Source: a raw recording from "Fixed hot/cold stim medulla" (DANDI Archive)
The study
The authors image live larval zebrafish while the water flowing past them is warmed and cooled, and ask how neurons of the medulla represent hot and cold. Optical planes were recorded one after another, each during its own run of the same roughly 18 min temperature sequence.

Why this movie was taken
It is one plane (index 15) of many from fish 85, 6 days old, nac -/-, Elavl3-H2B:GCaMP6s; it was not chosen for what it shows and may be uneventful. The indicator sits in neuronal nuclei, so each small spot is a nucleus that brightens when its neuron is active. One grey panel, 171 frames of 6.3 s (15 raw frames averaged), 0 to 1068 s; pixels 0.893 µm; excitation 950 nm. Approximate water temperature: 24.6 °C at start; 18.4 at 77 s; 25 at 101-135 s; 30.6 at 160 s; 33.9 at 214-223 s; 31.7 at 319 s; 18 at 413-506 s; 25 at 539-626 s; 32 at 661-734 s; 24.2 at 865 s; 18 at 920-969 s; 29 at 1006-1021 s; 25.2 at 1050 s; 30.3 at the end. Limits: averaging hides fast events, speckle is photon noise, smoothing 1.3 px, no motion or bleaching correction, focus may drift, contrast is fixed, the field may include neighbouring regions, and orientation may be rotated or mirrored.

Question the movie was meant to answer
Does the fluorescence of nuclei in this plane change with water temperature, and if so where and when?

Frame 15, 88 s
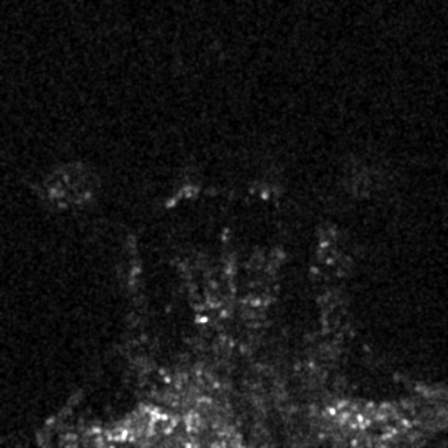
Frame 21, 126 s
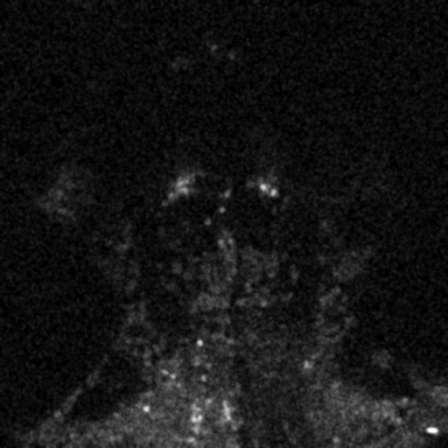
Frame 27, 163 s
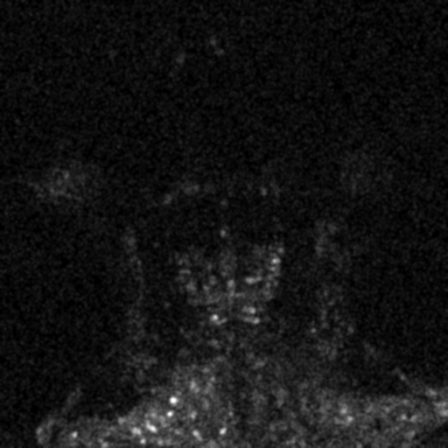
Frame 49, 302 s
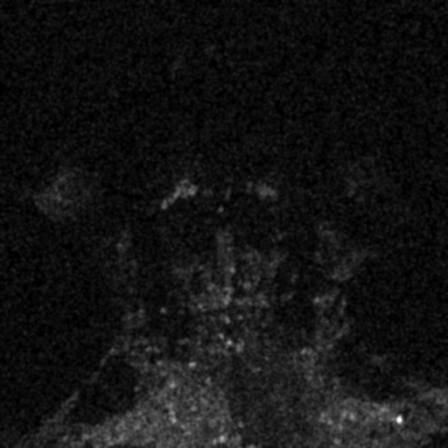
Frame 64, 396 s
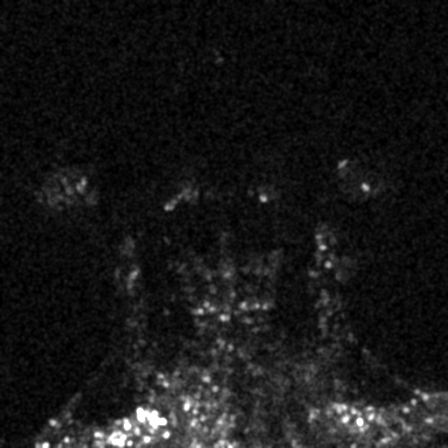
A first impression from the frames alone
One late-onset, long-lasting neuron may recur after every cooling; I earlier called it a warming cell. The neuron that brightened at 82-88 s while its neighbours fell silent lies, by eye, at the same place as the nucleus that joins at about 421 s. That nucleus outlasts the 471 s burst and is still visible at 509-515 s, and a nucleus there is again among the last visible at 980-986 s. If it is one cell, warming does not drive it: in the second cooling it rises about 8 s into the hold at 18 °C. In the short first dip the same lag would place its rise after the minimum, imitating a warming response. A delayed, slowly decaying neuron could integrate cold exposure, for example to sustain an escape state. The match of position and the integrator role are my inference; the brightening at each time is seen.

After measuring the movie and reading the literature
One late cold cell is probably two neighbours
A spot in a young zebrafish's hindbrain that seemed to be one neuron coming on late after all three coolings is probably two touching nuclei, each clearly active in only two of the three, and only one of them comes on after the water has already reached 18 °C.

The first reader proposed that one nucleus at the outer end of the transverse rows comes on late after every cooling and stays on. The brightening is there in 3 of 3 coolings. What probably fails is the identity: A is clear in 2 of 3 coolings, B in 2 of 3, and neither in all three.

The decisive tests, a depth-locked recording and dips of graded length, cannot be run here, and one control spoke partly against me. I registered the midline column with the target masked out. The spot's centroid shifts 3.7 px between the first and third coolings and 2.7 px within the second, on any of five registration surrounds. But 4 of 15 other separated nuclei also shift 2.5 px or more between coolings, against a median of 0.9. Two fixed sources still fit better than one, and better than one source free to wander (21.9, 60.6 and 29.0 million). My first version of this comparison was wrong and is withdrawn. The second cooling alone recovers both positions; the first and third do not.

Under the two-nucleus fit, A rises at 402 s while the water is still cooling past 19 °C. In the first dip its rise falls in the frame that contains the temperature minimum, so the order there is unresolved; it peaks at 82-94 s. Since 0 of 4 separate warmings drive A or B, the reader was right that warming is not the cause. B rises at about 415-421 s and 924-937 s, after 18 °C is reached, and lasts until about 21-23 °C. The '8 s into the hold' onset belongs to B, the first-dip brightening mainly to A. A's left flank in the first dip might be a weak B or bleed-over from a clipped peak.

Integration is untested. A 15 s leaky integral (R² 0.91) and a plain 16 s delay (R² 0.92) fit B equally, and slow nuclear GCaMP6s adds lag. The escape role has no evidence, because no behaviour was recorded.

Could the data's making have produced this? A single optical plane projects nuclei at different depths into touching spots, and thermal focus change could swap them; neutral-temperature images do differ over the run. So A's silence in the third cooling and part of B's delay may be optical. The 6.3 s averaging blurs onsets by one frame but cannot create B's lag after 18 °C in both coolings; 1.3 px smoothing and display clipping widen and flatten the spots. The clip covers nearly the whole recording, so excerpting is not a cause.

The adjacent plane does not confirm the pair. A coarse screen finds 15 of 1,636 delayed, sustained nuclei in five other movies. The nearest paper opened, PMC10310322, describes cold-excited hindbrain and midbrain cells and cites temperature-integrating ones. What remains is chiefly a corrected identification of one spot.

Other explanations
(1) One nucleus throughout, whether a cold integrator or simply lagging, its position displaced by focus, tilt or local deformation: about 20%. For: focus changes with temperature; 4 of 15 control nuclei shift as much as 2.5 px or more; the two fitted centres are closer than a nucleus width; the first cooling alone does not return B. Against: one wandering source fits worse than two fixed ones (29.0 vs 21.9 M), and registration on any of five surrounds leaves the shift.
(2) Focus change contributes to B's delay or A's silence in the third cooling (compatible with two nuclei): about 40%. For: the registration offset relaxes as B rises; neutral-temperature images early and late correlate only 0.42-0.82. Against: a coarse focus proxy is alike in the three coolings, -0.26 to -0.39.
(3) Warming-driven cell in the first dip: under 5%. A rises during cooling in the second event and 0 of 4 separate warmings drive A or B.
(4) Slow nuclear indicator and tissue thermal lag explain the outlasting in part: likely. Among 35 peaks in the first dip, most peaked at frame 13 (15) or 14 (8); the target was one of 2 at frame 15.

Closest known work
PMC10310322 (opened by keyword passages; nuclear GCaMP6s, larval zebrafish, random laser heat): same: a cluster excited by colder temperature, predominantly in hind- and midbrain; it cites earlier work (2019, not opened) on neurons consistent with integrating temperature fluctuations, and notes slow nuclear GCaMP6s. Differs: no cooling to 18 °C by flow and, in the passages read, no single delayed cold nucleus. Left as new: only one example of a cold nucleus (B) with a rise after 18 °C is reached in 2 of 2 clear coolings, beside an earlier one.
PMC12151342 (opened by keyword passages): temperature coupled to behaviour, mixed-selectivity cells; no delayed cold neuron in the passages read.
PMC10624821 (not opened; abstract): fly thermosensory ON responses; different animal and dynamics.

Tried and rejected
The first one-nucleus comparison was invalid and was redone. An earlier choice of 'isolated' neighbours was made after the fact; a preset 8 px separation rule replaced it and was less favourable (4 of 15 moved 2.5 px or more). Crowded neighbours moved up to about 3 px. Whole-frame registration was too coarse for the column. Plane 14 could not confirm the pair: mean cross-plane correlation 0.53. The focus proxy was coarse. Leaky integral and delay could not be separated for B; neither fits A (R² 0.39-0.41).

